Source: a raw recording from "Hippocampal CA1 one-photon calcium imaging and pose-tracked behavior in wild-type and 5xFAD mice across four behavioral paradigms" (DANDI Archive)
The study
The authors recorded dorsal CA1 in freely moving wild-type and 5xFAD (Alzheimer's model) mice in open fields and a contextual fear task, some after saline or the NMDA-receptor blocker MK-801. The collection is for asking how CA1 cells represent place, movement, objects and context across days, genotypes and treatments.

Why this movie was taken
It is one of 201 sessions, not chosen for its content. A wild-type female, 11 months old, explores a round 98 cm open field on day 2 of 3. MK-801 (0.3 mg/kg i.p.) was given about 3 min before the clip, which starts 71 s into the session. GCaMP6s brightens as calcium rises in active neurons, seen through a GRIN lens with a head-mounted miniscope. Left: fluorescence. Right: local rise above each pixel's baseline (black 0, white +32.2%), diffuse background removed, so field-wide changes show only on the left. Clip 0 to 59.43 s, 178 frames about 0.34 s apart, each averaging 10 raw frames, so fast changes are blurred; 2.53 µm per pixel. Motion was corrected by the authors; compression leaves blocky texture. Scored behaviour: by the wall throughout, 1-3 cm/s; rearing at 8.6-9.6, 15.1-20.8, 22.0-22.8, 24.7-28.1 and 51.1-51.9 s.

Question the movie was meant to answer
Which CA1 cells change in calcium, when, and is there any relation to the mouse's behaviour soon after MK-801?

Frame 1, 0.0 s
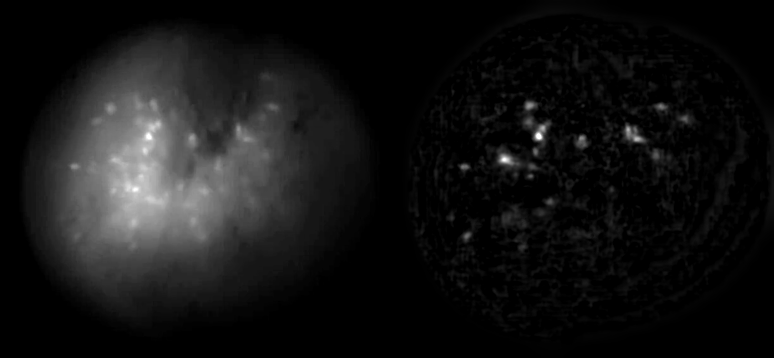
The cells in view are dorsal CA1 neurons, probably mostly pyramidal cells, the hippocampus's main output. CA3 and entorhinal inputs excite their dendrites, while local interneurons limit which of them fire. When a cell fires, calcium enters mainly through voltage-gated channels, and GCaMP6s brightens and then fades over a second or more, so each bright soma reports recent spiking, especially bursts. In other recordings, many of these cells fire only at particular places, so a sparse, changing set is active at any moment.

MK-801 plugs open NMDA receptors, removing part of the synaptic drive and plasticity signal; by also weakening excitation of interneurons, it could disinhibit some cells. Minutes after injection, the block is probably still building.

Now the mouse is by the wall and not rearing, and roughly a dozen scattered cells are above their own baselines. Two are strongest, both in the brighter tissue on one side of the dark, probably vascular, gap; a small cluster across the gap is moderately raised. Many somata bright in raw fluorescence show little rise, so they probably carry high resting signal or more indicator rather than new firing. CA1 is therefore sparsely active, but one frame cannot reveal onset, drug effect or behavioural tuning.

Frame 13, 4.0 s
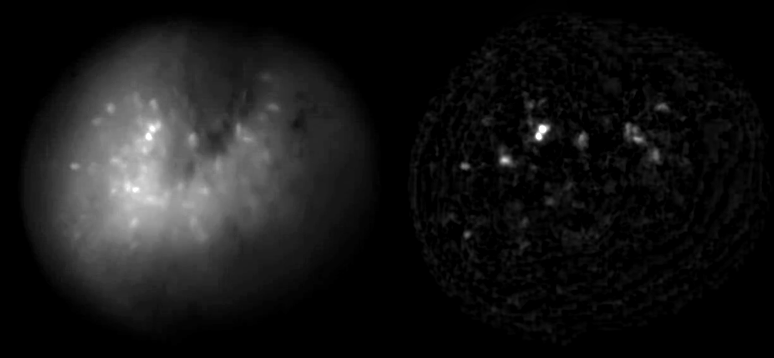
One CA1 neuron begins a new calcium transient while the rest of the active set stays much the same. This cell, immediately beside one of the two strongest cells, is only faintly raised at first, climbs sharply between 1.0 and 2.0 s, and is still bright at 4.0 s after a slight decline. A rise over about a second probably reflects a burst or run of spikes, with continued firing or slow GCaMP6s decay prolonging the signal. Its neighbour is already at the top of the measurable range, so whether it joined cannot be told; the two merge into one larger patch mainly because scattered light overlaps in one-photon imaging, and shared input is not established.

The other initially strong cell fades gradually, as do some weaker cells. The cluster across the dark gap dims slightly but persists, suggesting repeated firing or a slowly varying calcium level rather than one brief burst.

The mouse is moving slowly by the wall without rearing, so rearing did not trigger this event. Place, movement or spontaneous input could have, and a single transient cannot show an MK-801 effect.

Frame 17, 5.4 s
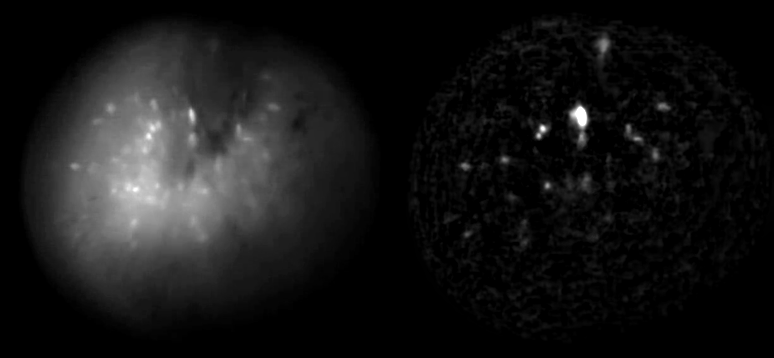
The active set in CA1 turns over: three more neurons fire at staggered times while the earlier ones wind down. A small cell in the brighter tissue and a blurrier source at the far end of the dark gap both rise by 4.4 s. The small one is strongest near 4.4-4.7 s, then fades, consistent with a brief burst. The blurred source, probably a cell lying out of focus, stays raised, with a faint tail that could be a process or scattered light.

A third neuron, bordering the gap, emerges at 4.7 s and climbs to the strongest signal in view by 5.0-5.4 s, clear even in raw fluorescence. This growth suggests a sustained spike train or repeated bursts. The dimmer cell beside it was already raised and does not follow its climb.

The earlier bright pair decays together, probably as firing slows and calcium is cleared. The raw glow of the whole field also swells by about a tenth, peaking at 4.4 s and subsiding by 5.4 s. Out-of-focus cells and neuropil could share a brief rise in activity, or blood volume may change, but the staggered somatic onsets argue against all cells discharging together. The mouse is still not rearing, so place, slow movement or internally generated input remain possible drivers.

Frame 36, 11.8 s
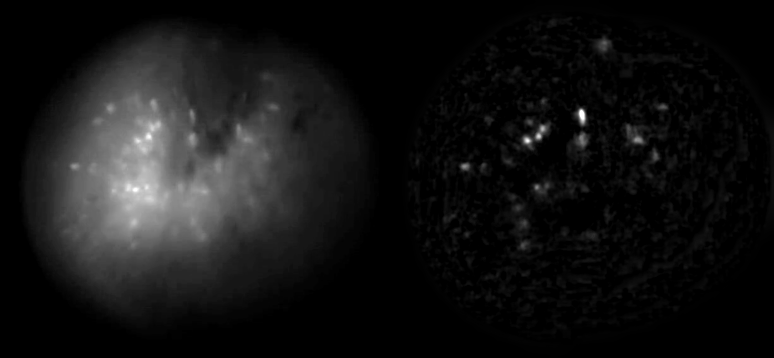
The tight cell pair in CA1's brighter tissue re-fires together with a third neighbour, and the three then go separate ways. The pair's dimmer member falls to about a third of its earlier signal by 7.4 s, and from 7.7 to 8.1 s it, its partner and a small cell on its other side all climb. Shared excitation or brief disinhibition could start them together, although scatter between neighbours adds apparent synchrony. The dimmer member then stays high through 10.7 s, its partner slowly declines, and the third cell is back near baseline by 9.7 s before firing again from 11.4 s. Common onset with unequal durations suggests that each cell's own drive shapes its later spiking.

The gap-bordering neuron dims until about 10.1 s, then partly rebounds at 10.7 s. Six seconds of signal with a rebound suggests renewed spiking as well as slow calcium clearance.

The other cell that was strong at the start also rises modestly at 8.7-9.7 s and then fades, overlapping the brief rear. The trio's climb comes half a second before rearing begins at 8.6 s, so the rear did not trigger it. The third cell's second burst follows the rear's end, and most other cells, including the cluster across the gap, change little.

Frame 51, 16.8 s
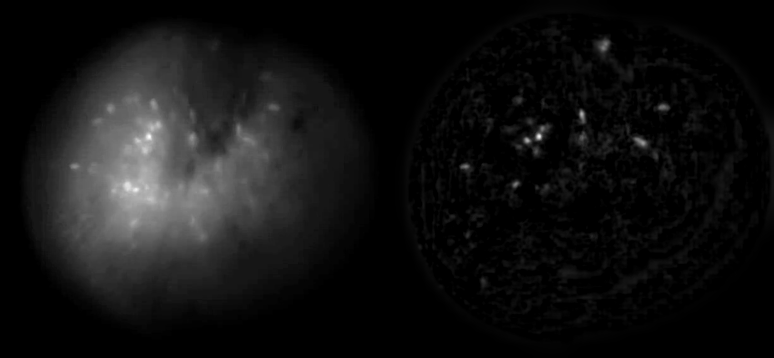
Firing in CA1 passes between neighbouring neurons as the mouse goes from slow walking into a long rear. In the tight trio in the brighter tissue, one end cell leads at 12.8 s, then the middle cell, weak until 13.4 s, jumps to strongest by 14.1 s and stays raised. Touching cells peaking in turn suggests partly separate input rather than one shared event.

A nearby neuron, faint at 12.8 s, climbs by 13.4 s, peaks near 14.1 s and has mostly faded by 16.8 s, as expected from a burst followed by slow calcium clearance. Its onset precedes the rear. The gap-bordering neuron declines steadily, its spiking probably waning.

After rearing begins at 15.1 s, two sources brighten by 16.1 s: an elongated one in the cluster across the gap, and the blurred one at the gap's far end. The blurred source also fired near 4.4 s without rearing, so rearing is not required for it; chance or changed sensory and head-posture input remain possible. An MK-801 effect cannot be isolated.

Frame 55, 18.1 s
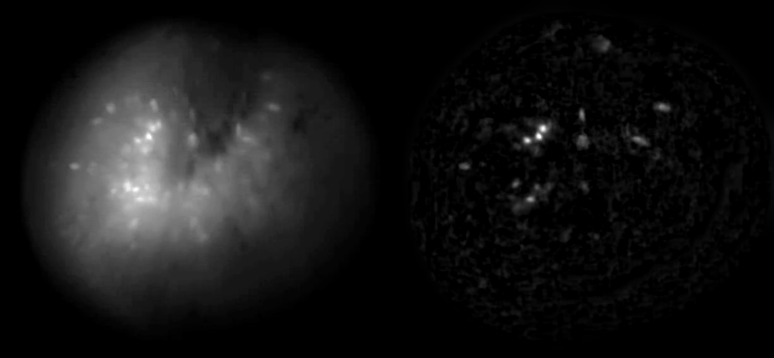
CA1 activity rises locally in the brighter tissue about 2.5 s into the ongoing rear, against a field-wide swell of background fluorescence. In the tight trio, the middle cell stays strong throughout, while the two end cells, weaker at 17.5 s, climb by 18.1 s until all three are bright together. Their firing now overlaps instead of passing in turn, so partly separate inputs can still converge, although scattered light from neighbours probably adds some of the apparent synchrony.

Almost at once, a second group starts up: one or more neurons just beyond the persistently bright somata lift off at 17.8 s and hold through 18.1 s. The raw glow climbs by about a tenth in this second over the entire field, not just around these cells. It probably reflects summed calcium in out-of-focus cells and neuropil, though blood-volume or focus changes could contribute.

Elsewhere, the rounded cell bordering the gap stays level, whereas the blurred source and the elongated source across the gap fade. Resolved somata are therefore recruited selectively even as the diffuse signal rises everywhere. The delay argues against a simple response to rear onset, but input during the rear remains possible.

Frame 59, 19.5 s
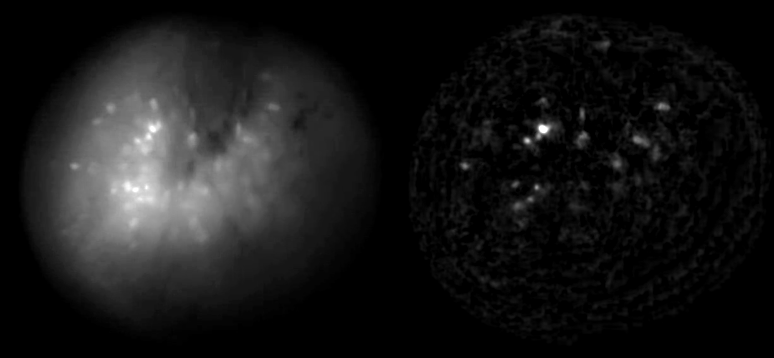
Firing in the tight CA1 trio separates again during the rear, with one end cell taking over, while diffuse fluorescence swells across the whole field. The end cell nearest the gap climbs by 18.5 s and is clearly dominant from 18.8 to 19.5 s, consistent with added spikes or a burst. The middle cell, strong since 14.1 s, falls over the same second, while the other end cell weakens slightly but persists. These opposite changes indicate that their overlap at 18.1 s was brief and did not reflect one shared drive, although scattered light may still lift neighbours.

The second group also changes members: an elongated source fades while a small soma beside it sharpens by 18.8 s and stays raised. Across the gap, another source emerges by 19.5 s as the blurred far-end source wanes.

The raw glow is now about a quarter above its low at 17.1 s. Somata with steady signal gain little contrast, so this is added diffuse light rather than brighter illumination. Summed activity in neuropil and out-of-focus cells could produce it, as could blood-volume or focus changes. With the mouse rearing throughout, posture alone does not explain the turnover among cells; changing sensory or internally generated input could.

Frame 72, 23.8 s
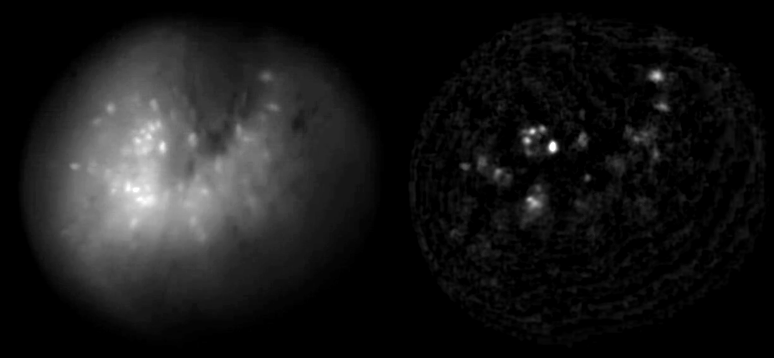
Two CA1 neurons begin strong, lasting transients late in the long rear, and a local group then joins them. By 20.1 s, a cell between the trio and the gap jumps to strongest while a rounder, slightly blurred cell across the gap lights up; both are clear in raw fluorescence. They stay bright through 23.8 s, across the end of that rear, walking and the 22.0-22.8 s rear. Repeated spiking plus slow GCaMP6s decay probably sustains them, and rearing posture alone does not explain them.

The trio's dominant end cell winds down, but the small cells around it start up in quick succession. The trio's outer end cell is up by 21.5 s, a new soma beside it by 21.8 s, and the trio's middle cell and another neighbour by 22.2 s. The first of these onsets precedes the short rear, so that rear did not start the sequence. By 23.8 s the middle cell has faded while the outer end cell and the new soma remain strong. Shared excitation or brief disinhibition could recruit them, with scatter adding synchrony.

Among the persistently bright somata, one small cell peaks at 20.1 s; another source strengthens from 21.5 s into a broader patch, probably adding neighbours or out-of-focus signal. An MK-801 contribution remains untestable here.

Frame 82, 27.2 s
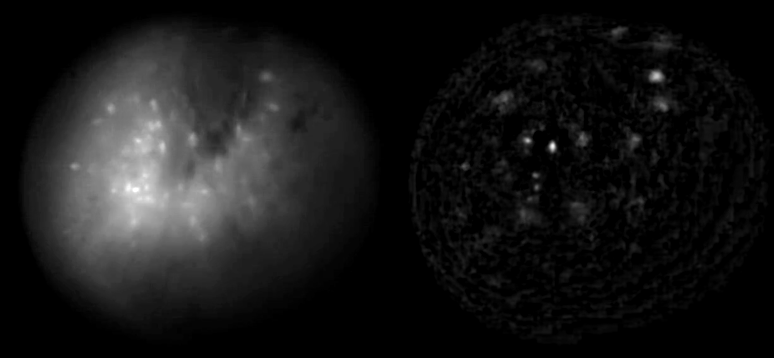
The locally recruited CA1 group winds down as a new rear begins at 24.7 s, while a different, looser set becomes active. Two of the group's somata strengthen by 24.5 s, before the rear, then most of the group fades by 26.2 s, as expected when spiking slows and calcium is cleared. One member rebounds at 26.5 s and stays brighter than the others, so their shared activity does not bind them to a common time course.

A broad hazy patch just beyond the persistently bright cells swells at 24.8-25.2 s, probably out-of-focus neurons or neuropil. A small soma between the group and those bright cells, faint at 24.8 s, lights sharply by 25.2-25.5 s and decays by 27.2 s, probably after a brief burst. Another diffuse source and a cell bordering the gap's far side rise around 25.5-26.5 s. These onsets cluster just after the rear starts, but turnover during earlier rears leaves chance or changing sensory input possible.

Of the two strong cells recruited by 20.1 s, the one across the gap levels off, favouring repeated firing. The one beside the gap has lost about half its signal in a steady slide, which slow decay after an early burst could largely explain.

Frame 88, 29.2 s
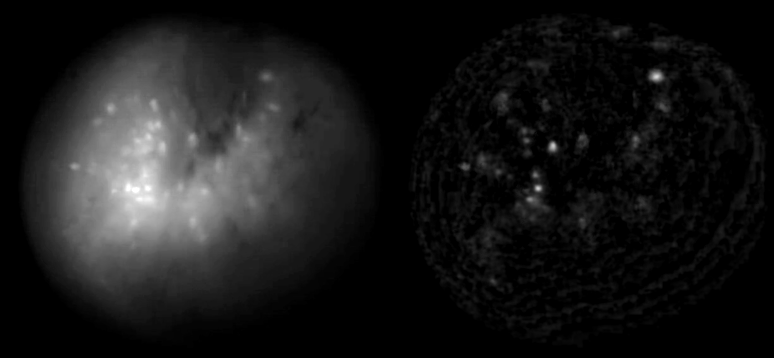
A compact group of CA1 neurons among the persistently bright cells fires again as the rear ends and walking resumes. Two small somata, only faintly raised until 27.9 s, climb together at 28.2 s. The weaker is the soma that had fired at 25.5 s, and the stronger lies where a small cell flashed at 20.1 s, so both are probably repeat firers. The stronger becomes clearly dominant by 28.5-28.9 s and is also distinct in raw fluorescence, while its partner gains less and is already fading by 29.2 s. A third soma beside them emerges within a surrounding haze, probably out-of-focus cells or neuropil. Shared excitation or local disinhibition could start them together, with different spike counts separating their later courses; scatter may exaggerate the synchrony. The rear ends at 28.1 s, too close to this onset to say which came first.

The group member that rebounded at 26.5 s fades, as does a blurred cell across the gap. Of the two long-lasting cells, the one across the gap holds steady while the other declines slowly, so their prolonged activity probably reflects separate drive. Nothing here isolates an MK-801 effect.

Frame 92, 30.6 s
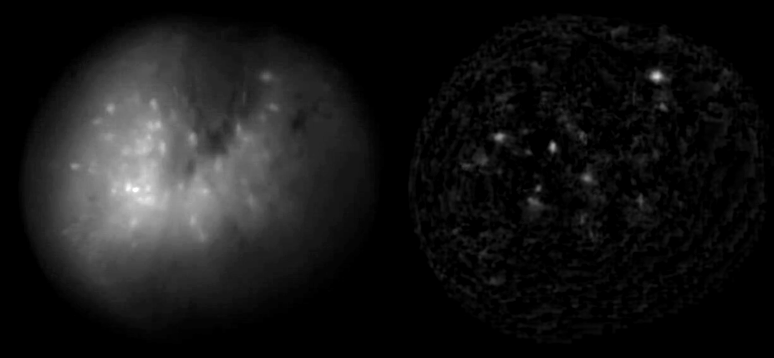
The compact CA1 group winds down within about two seconds of its peak, while two other neurons start up separately during slow walking. In that group, the weaker partner is nearly at baseline by 29.9 s and the dominant soma fades steadily through 30.6 s. This fits spiking that has stopped or slowed while calcium is cleared. The hazier third source outlasts the partner, so their shared start did not set a shared duration.

Beyond the earlier recruited group, on the side away from the gap, a neuron jumps from near baseline at 29.5 s to bright at 29.9 s, peaks near 30.2 s and stays raised, probably after a burst. A blurrier source near the gap's inner end, which also brightened near 21 s, returns at 30.6 s and is perhaps a cell below focus. Both start over a second after the rear ended, so rearing is not needed; place, movement or internal input could drive them.

The long-lasting cell across the gap is still level after ten seconds, further supporting repeated firing. The one beside the gap has fallen to about a third of its peak, so slow calcium decay with little added spiking could account for most of its persistence.

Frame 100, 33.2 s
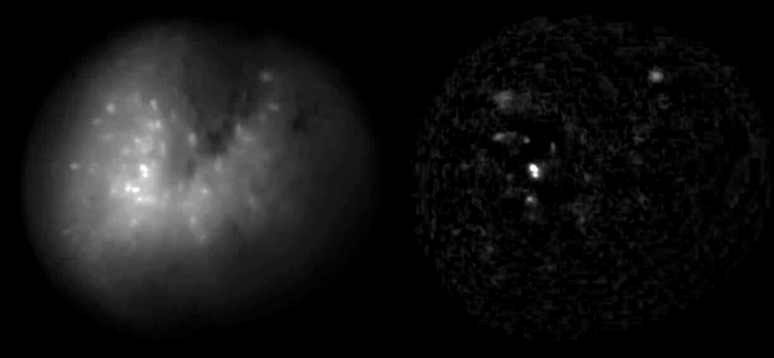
Two touching CA1 neurons, between the persistently bright somata and the gap, start the strongest transients of this interval during slow walking. Neither stands out at 31.6 s; the one nearer the persistent cells leads at 31.9 s, and by 32.2 s its neighbour has caught up or overtaken it. The leading cell lies where a soma fired at 25.5 and 28.2 s, so it is probably firing again. Both stay very bright through 33.2 s and are distinct in raw fluorescence, suggesting bursts with continued spiking. Shared excitation or local disinhibition could explain the near-joint start, although scatter between touching cells may exaggerate it. The last rear ended over three seconds earlier, so rearing is not the trigger; place, movement or internal input remain possible.

Of the two long-lasting cells, the one beside the gap fades to about a fifth of its peak, while the one across it dims but persists, supporting separate drive. The source at the gap's inner end brightens only briefly. The trio's outer end cell also fires weakly, peaking at 32.6 s, and a diffuse, probably out-of-focus source appears at 33.2 s.

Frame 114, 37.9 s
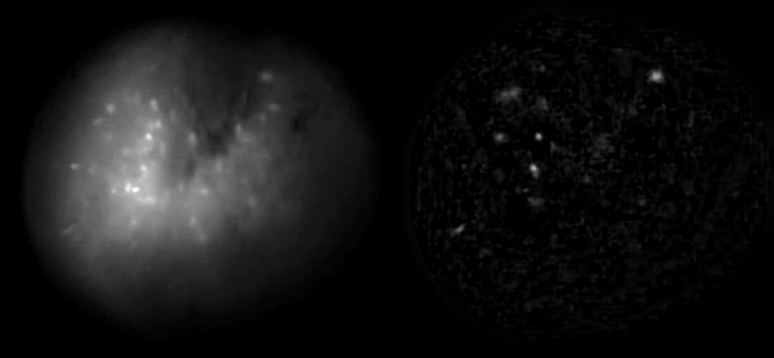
The trio's middle neuron fires again and takes over as the touching pair winds down, with the mouse still walking slowly by the wall. This cell, near baseline since about 25 s, is modestly raised at 34.9 s, is the strongest from 35.3 to 36.9 s, then fades by 37.9 s. This rise within about a second followed by slower decay suggests a burst and then calcium clearance. The trio's outer end cell fades as it climbs, so the two still do not share a firing pattern, and a neuron that was active in three earlier episodes has been recruited once more.

Both members of the pair dim from about 34.9 s, one faster than the other, so their near-joint start did not set equal durations. The neuron that fired at 29.9 s and the diffuse source fade by about 35.6 s and partly recover by 37.9 s, suggesting renewed activity. The long-lasting cell across the gap stays bright, while an elongated source, perhaps a tilted cell or process, appears by 37.3 s at the tissue's outer edge.

No rearing accompanies this turnover, leaving place, walking or internal input as possible drivers.

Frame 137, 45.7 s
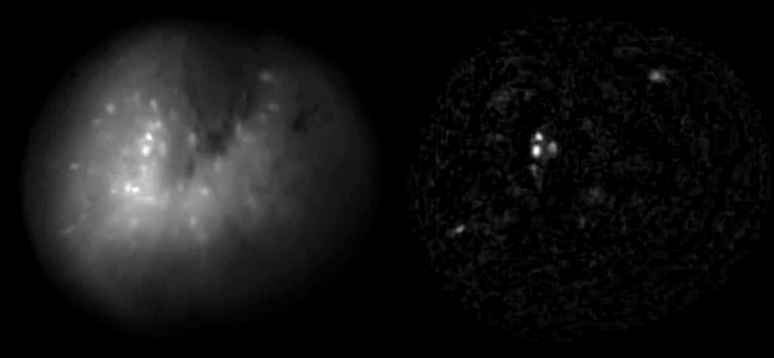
CA1 firing concentrates in a small chain of neurons on the gap's brighter side, made of the earlier trio and two cells next to it, which recruits members in sequence while the mouse keeps walking slowly by the wall. The trio's middle soma, dimmed by 39.3-40.6 s, fires again by 41.3 s. The cell beside it, only faint at 41.6 s, is the strongest in view by 42.0 s and distinct in raw fluorescence. It stays bright through 45.7 s, probably from repeated spikes plus slow GCaMP6s decay. Meanwhile the middle soma weakens and the trio's gap-side end lights briefly at 42.6 s, with a faint curved streak leading away that could be a process. By 45.3 s the middle soma is bright again, and a rounder source appears toward the gap at 45.7 s. This re-firing suggests partly separate drives on neighbouring cells, though scatter adds some overlap.

The neuron that fired at 29.9 s fades by 41.6 s and the diffuse source by 45.7 s. The long-lasting cell across the gap dims but persists after some 25 s. No rear has occurred since 28.1 s, so place, walking or internal input remain possible drivers.

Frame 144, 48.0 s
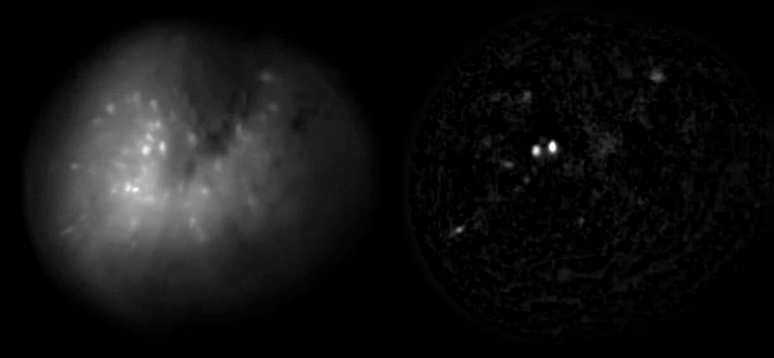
The chain's gap-side neuron fires strongly and becomes the leader as one of its neighbours falls silent. The rounder source, only moderately raised at 45.7 s, jumps to the strongest signal in view by 46.0 s and sharpens into a compact soma that is also distinct in raw fluorescence. It lies where the long transient beside the gap began at 20.1 s, so the same neuron has probably been recruited again. Its jump within a frame or so fits a burst, and by 48.0 s it has lost about a fifth of its peak, so slow GCaMP6s decay with perhaps some continued spiking would account for it.

The soma that had re-fired by 45.7 s fades steadily and is nearly at baseline by 48.0 s, while the cell beside it dims only slightly. Neighbours thus start and stop separately, which again favours partly different drives; local inhibition of the fading cell is possible but untested.

A weaker soma away from the gap emerges at 46.0 s and persists. The long-lasting cell across the gap and the elongated outer-edge source also remain active. The mouse is still walking slowly without rearing, so this burst needs no rear; place or internal input could drive it.

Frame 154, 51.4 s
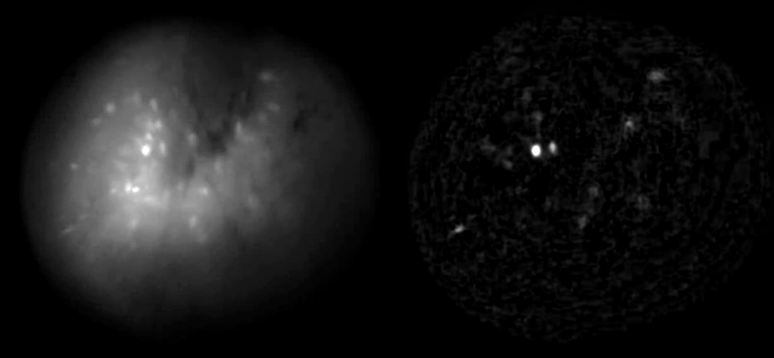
The gap-side leader winds down as its neighbour, the chain cell that took the lead at 42.0 s, fires again and overtakes it. This neighbour, still raised at 48.0 s, steps up between 48.0 and 48.7 s to the strongest signal in view, obvious in raw fluorescence, peaks near 49 s and loses only about a fifth by 51.4 s. A strong burst followed by continued spiking and slow calcium clearance would fit. The gap-side neuron falls by about half over the same three seconds, further supporting partly separate drive. The step comes over two seconds before the 51.1 s rear, so rearing did not trigger it.

The outer-edge source dims by 49.7 s and partly recovers by 50.4 s, suggesting renewed activity, while the long-lasting cell across the gap persists.

By 51.4 s, just after rearing begins, several weak sources emerge around the chain and across and below the gap. The raw glow climbs over the whole field too, by about a sixth, but it starts rising from 49.4 s, well before the rear. Out-of-focus activity, focus or blood-volume changes could underlie the glow, and rear-related input or chance the weak recruits. No MK-801 effect can be separated.

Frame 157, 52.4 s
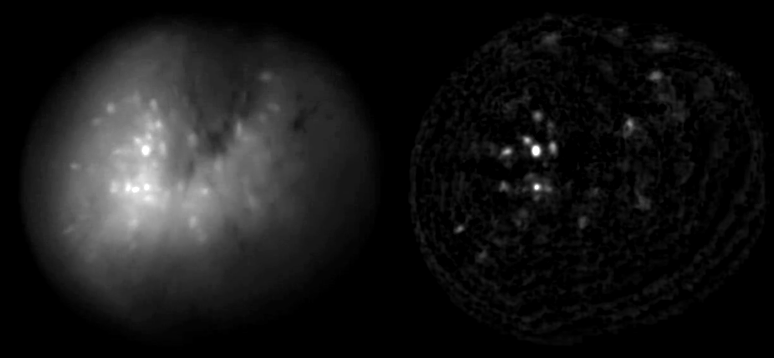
A bout of recruitment spreads through CA1's brighter tissue as the short rear ends, adding neurons around the still-bright chain leader. By 51.7 s, a soma farther from the gap and one beyond the chain both climb. The trio's outer end cell, beside the leader, is faint at first and becomes distinct by 52.4 s. A small soma among the persistently bright cells, absent at 51.7 s, appears at 52.0 s and is sharp in raw fluorescence by 52.4 s, with weaker neighbours; it sits where a cell led the compact group at 28.5 s.

These onsets, staggered by a few tenths of a second, suggest a shared rise in excitation or brief disinhibition that cells join at different times. The field-wide raw glow reaches more than a quarter above its low at 49.4 s, perhaps from out-of-focus cells and neuropil. Sideways brain movement stays below half a micrometre, so it did not create these signals; a small focus shift could add to the glow but would not readily explain such selective gains.

The first recruits rise during the rear and the small soma around or after its end at 51.9 s, so rear-related input is possible but unproven. One source across the gap recruited at 51.4 s is still raised; the other weak ones there gain little.

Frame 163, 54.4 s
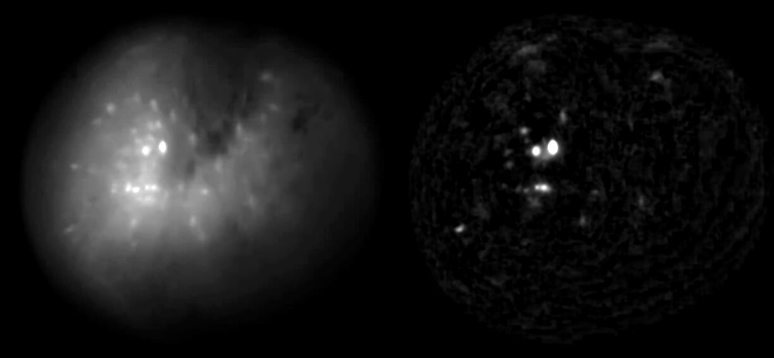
The recruitment that surrounded the rear collapses, and CA1 firing concentrates in two neighbouring pairs of neurons as the mouse walks slowly. The neuron on the gap side of the chain leader, only modestly raised at 52.7 s, surges by 53.1 s and is the strongest in view from then on, distinct in raw fluorescence. A burst followed by continued spiking would explain this. The former leader, which had been sinking, now holds level at less than half the newcomer's signal, so the two again seem partly independently driven; the haze between them is probably scattered light.

Among the persistently bright cells, the small soma that lit at 52.0 s weakens while its gap-side neighbour rises from 53.4 s and overtakes it by about 53.7-54.1 s, a similar handover.

Most other recruits fade within two seconds, as expected after brief bursts, and one source across the gap is lost; the outer-edge source persists. The field-wide glow subsides as well. The surge comes about a second after the rear ended, so a delayed rear-related influence is possible, but place, walking or internal input fit equally well.

